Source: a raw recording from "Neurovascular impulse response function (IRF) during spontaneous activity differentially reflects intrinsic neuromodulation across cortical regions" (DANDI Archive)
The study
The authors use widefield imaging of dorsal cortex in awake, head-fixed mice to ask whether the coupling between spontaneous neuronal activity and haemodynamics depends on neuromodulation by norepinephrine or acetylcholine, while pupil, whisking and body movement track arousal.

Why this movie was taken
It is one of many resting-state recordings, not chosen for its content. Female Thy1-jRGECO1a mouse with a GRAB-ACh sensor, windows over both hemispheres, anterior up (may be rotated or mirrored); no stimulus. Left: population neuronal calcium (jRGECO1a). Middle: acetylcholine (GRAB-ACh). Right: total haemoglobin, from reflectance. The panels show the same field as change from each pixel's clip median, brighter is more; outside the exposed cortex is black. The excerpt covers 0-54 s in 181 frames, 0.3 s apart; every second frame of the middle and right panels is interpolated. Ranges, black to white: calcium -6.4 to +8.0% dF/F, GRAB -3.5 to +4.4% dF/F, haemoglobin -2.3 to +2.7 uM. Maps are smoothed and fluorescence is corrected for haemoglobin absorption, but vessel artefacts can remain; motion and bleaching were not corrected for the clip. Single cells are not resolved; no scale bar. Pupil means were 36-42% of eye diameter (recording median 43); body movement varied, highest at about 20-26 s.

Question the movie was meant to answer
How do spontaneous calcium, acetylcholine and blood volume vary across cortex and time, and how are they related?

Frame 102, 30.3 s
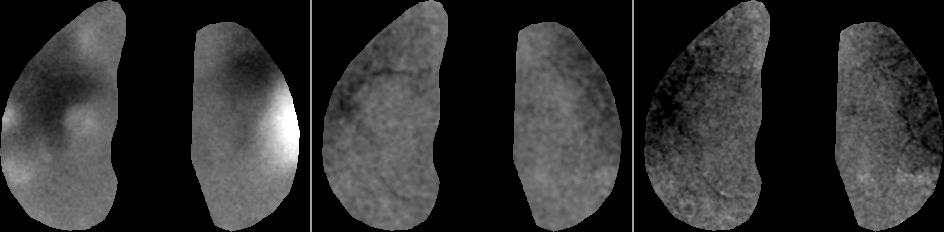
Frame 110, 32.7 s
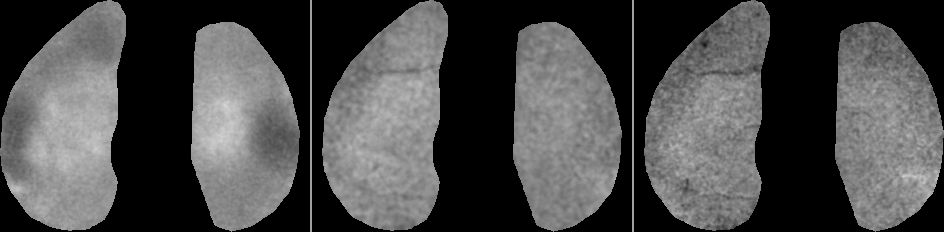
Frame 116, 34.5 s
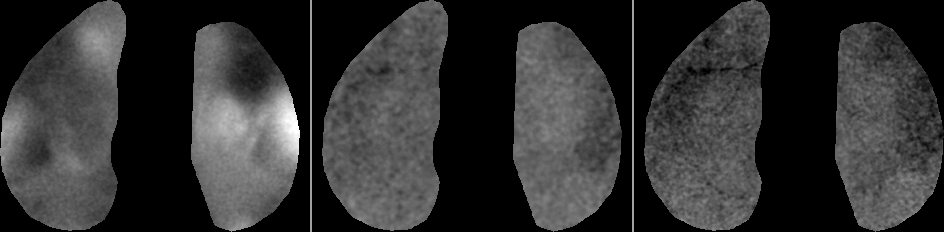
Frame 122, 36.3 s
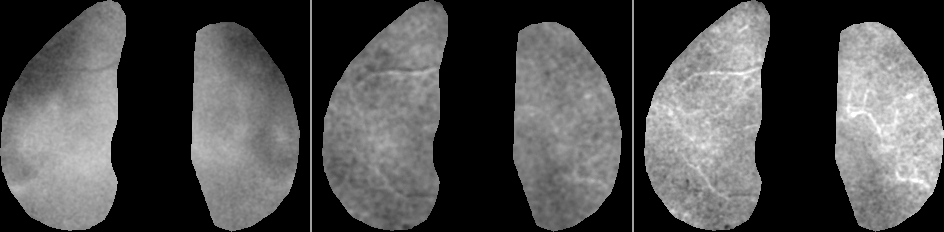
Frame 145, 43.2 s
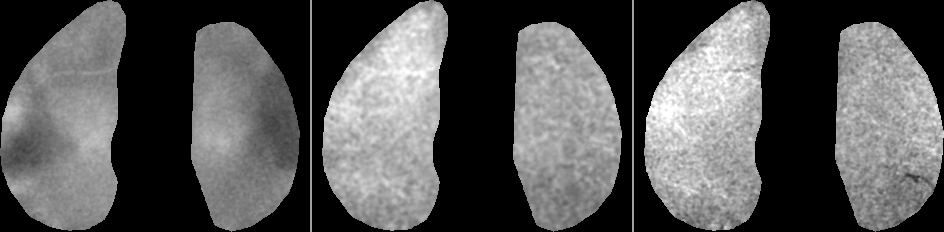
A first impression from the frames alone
GRAB-ACh shows regional patches that resemble the neuronal calcium map rather than the haemoglobin map. Seen: at 35.4 s (a measured frame for GRAB-ACh) the larger hemisphere has two darker GRAB-ACh zones, anterolateral and posterior-lateral, and the smaller hemisphere has a darker lateral patch. jRGECO1a is low in closely similar places. Haemoglobin is low only anterolaterally and relatively raised in the larger hemisphere's posterior-lateral cortex. A fainter lateral match recurs at 38.4 s. The notes describe acetylcholine as diffuse and put its local structure down mainly to absorption; haemoglobin alone does not readily give this posterior-lateral patch. Inference: acetylcholine release may be shaped locally at terminals, or the green channel may carry activity-linked signal from jRGECO1a leakage or flavoprotein autofluorescence. The contrast is weak and the match was judged by eye.

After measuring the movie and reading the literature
Calcium-like patches in acetylcholine signal are probably optical crosstalk
The acetylcholine movie carries a faint copy of the neuronal calcium map, seen in five of six movies including one with a norepinephrine sensor, and because the copy has no measurable delay it is probably red-indicator light leaking into the green-sensor frames, although no control without a working sensor was available to prove this.

The control that would settle this, a mouse without a working green sensor, was not among the files, so the cause below is inferred.

Acetylcholine reaches cortex from basal forebrain axons that largely fire together, so a patchwork copying local neuronal activity would be of interest. The first reader saw one in the GRAB-ACh panel at 35.4 s and 38.4 s.

The patches are partly real. In the larger hemisphere's posterior-lateral cortex at 35.4 s, GRAB is 0.37% and calcium 1.97% below the cortical mean while haemoglobin is near it; the area repeats at 38.4 s. Other parts fail: GRAB maps resemble haemoglobin more than calcium (r 0.80 and 0.40 over the clip), the anterolateral patch is mostly haemoglobin-linked, and the smaller hemisphere matches poorly at 35.4 s.

The reader's test, regressing GRAB jointly on calcium and haemoglobin, gives a calcium weight of 0.108, or 0.090 once each pixel's response to cortex-wide signals is removed, far outside time-shift nulls. A zero-lag spike appears in 5 of 6 movies, from 4 of 5 mice; the sixth is too noisy to judge.

Timing points to optics. The weight 0.3 s later is 3-10% of the spike in four of the five movies and 25% in mouse 211. Simulated sensors with 0.3-1.5 s decay would peak later than zero; only something as fast as about 0.1 s could pass. The one norepinephrine-sensor movie shows the spike too, where acetylcholine cannot be the cause.

A cause is published for what appears to be the same rig: blue light excites jRGECO1a, and 3-9% of its fluorescence is estimated to enter the green-sensor frames, uncorrected.

Several measurements go against a pure crosstalk account. That paper found 5% already too much to subtract, whereas this clip needs about 9% and other mice more; a brighter red frame could explain it, unmeasured. The weight rises with spatial scale, and slopes for low and high calcium match only in this movie. A slow tail beyond crosstalk is clear in mouse 211 and weaker in two other acetylcholine-sensor movies. Cortex-wide calcium weight is larger with the acetylcholine sensor than in the one norepinephrine movie, so real acetylcholine dynamics are not excluded.

Shared haemoglobin-correction error is only partly tested, because oxy and deoxy maps were not separate. Flavoprotein signal should last longer.

The source paper was not found; its record is silent on this. The finding is most likely (about 80%) a known crosstalk artefact, useful as a caution for mapping local neuromodulator signals in these recordings.

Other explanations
1. Local acetylcholine release. For: 3 of 4 GRAB-ACh movies have a slow tail 2.5-5 null SDs above zero, and the cortex-wide Ca weight is 0.35-0.77 in the four GRAB-ACh movies against 0.09 in the NE movie. Against: no delay or clear tail in this clip, and a spike with GRAB-NE. About 6% as main cause here.

2. Flavoprotein autofluorescence. For: green, 470 nm-excited, sensor-independent. Against: published corrected signals last through seconds of stimulation (text only); this kernel has no such tail. About 4%.

3. Shared haemoglobin-correction error in both fluorescence channels. For: GRAB clearly retains Hb; zero-lag coupling is what this predicts. Against: Ca shows little zero-lag Hb here (r 0.07; kernel 0.004, z 0), though r(Ca,Hb) is 0.25-0.27 in mice 110 and 280. Oxy and deoxy maps were not separate, so an error orthogonal to total Hb is untested. About 7%.

4. jRGECO1a leak into the 525 nm reflectance. Against: no zero-lag Hb feature in this clip; mouse 211 has a slight negative one (-0.023, z -2). About 2%.

5. A fixed sensor-gain map multiplied by cortex-wide signals. It inflates the weight (0.108 to 0.090 here) and about 40-50% of the slow tails in mice 211 and 110, but the spike survives its removal. About 1%.

6. Noise: excluded by time shifts.

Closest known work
Nearest, opened: PMC11177117, the widefield rig paper with jRGECO1a and GRAB-ACh3.0. Same: jRGECO1a excited at 470 nm, 3-9% crosstalk, in vivo cross-correlation test, no correction applied, EGFP or mutant sensor suggested as control. Different: it judges the benefit of correction minimal, found 5% already overcorrecting, and attributes most covariance to physiology. Its retrieved text has no haemoglobin-controlled kernel, regional patches or NE comparison; supplementary figures not seen. What is left as new is only the size and timing of the zero-lag copy in these public recordings.

PMC10238096 (opened): cholinergic and noradrenergic axons broadly synchronised, with some heterogeneity; bears on expectation only.

PMC5759369 (opened): flavoprotein signal with blood-flow correction; bears on rival 2.

PMC13251989 (opened): regional ACh differences by photometry; no widefield calcium map in the passages read.

PMC10661869 (Lohani et al. 2022, cited): not open, so untested.

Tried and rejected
Noise: rejected by time shifts. Processing of the excerpt: the interpolation cannot have produced the result, since only measured GRAB/Hb frames entered the fits; median subtraction and display scaling act alike at every time and cannot create a zero-lag spike that vanishes on time shift; removing the map mean or sensor-gain effects does not create it, since it survives removal of each pixel's cortex-wide response; saturation is under 0.5%. The authors' upstream haemoglobin correction could have contributed (rival 3, only partly tested). Sampling at 0.3 s hides delays or decays near 0.1 s. Haemoglobin alone: insufficient. An event special to 35-38 s: rejected. Electrode mouse as a negative: too noisy. Not possible: separate oxy/deoxy regressors, raw brightness ratios, mutant-sensor mice.

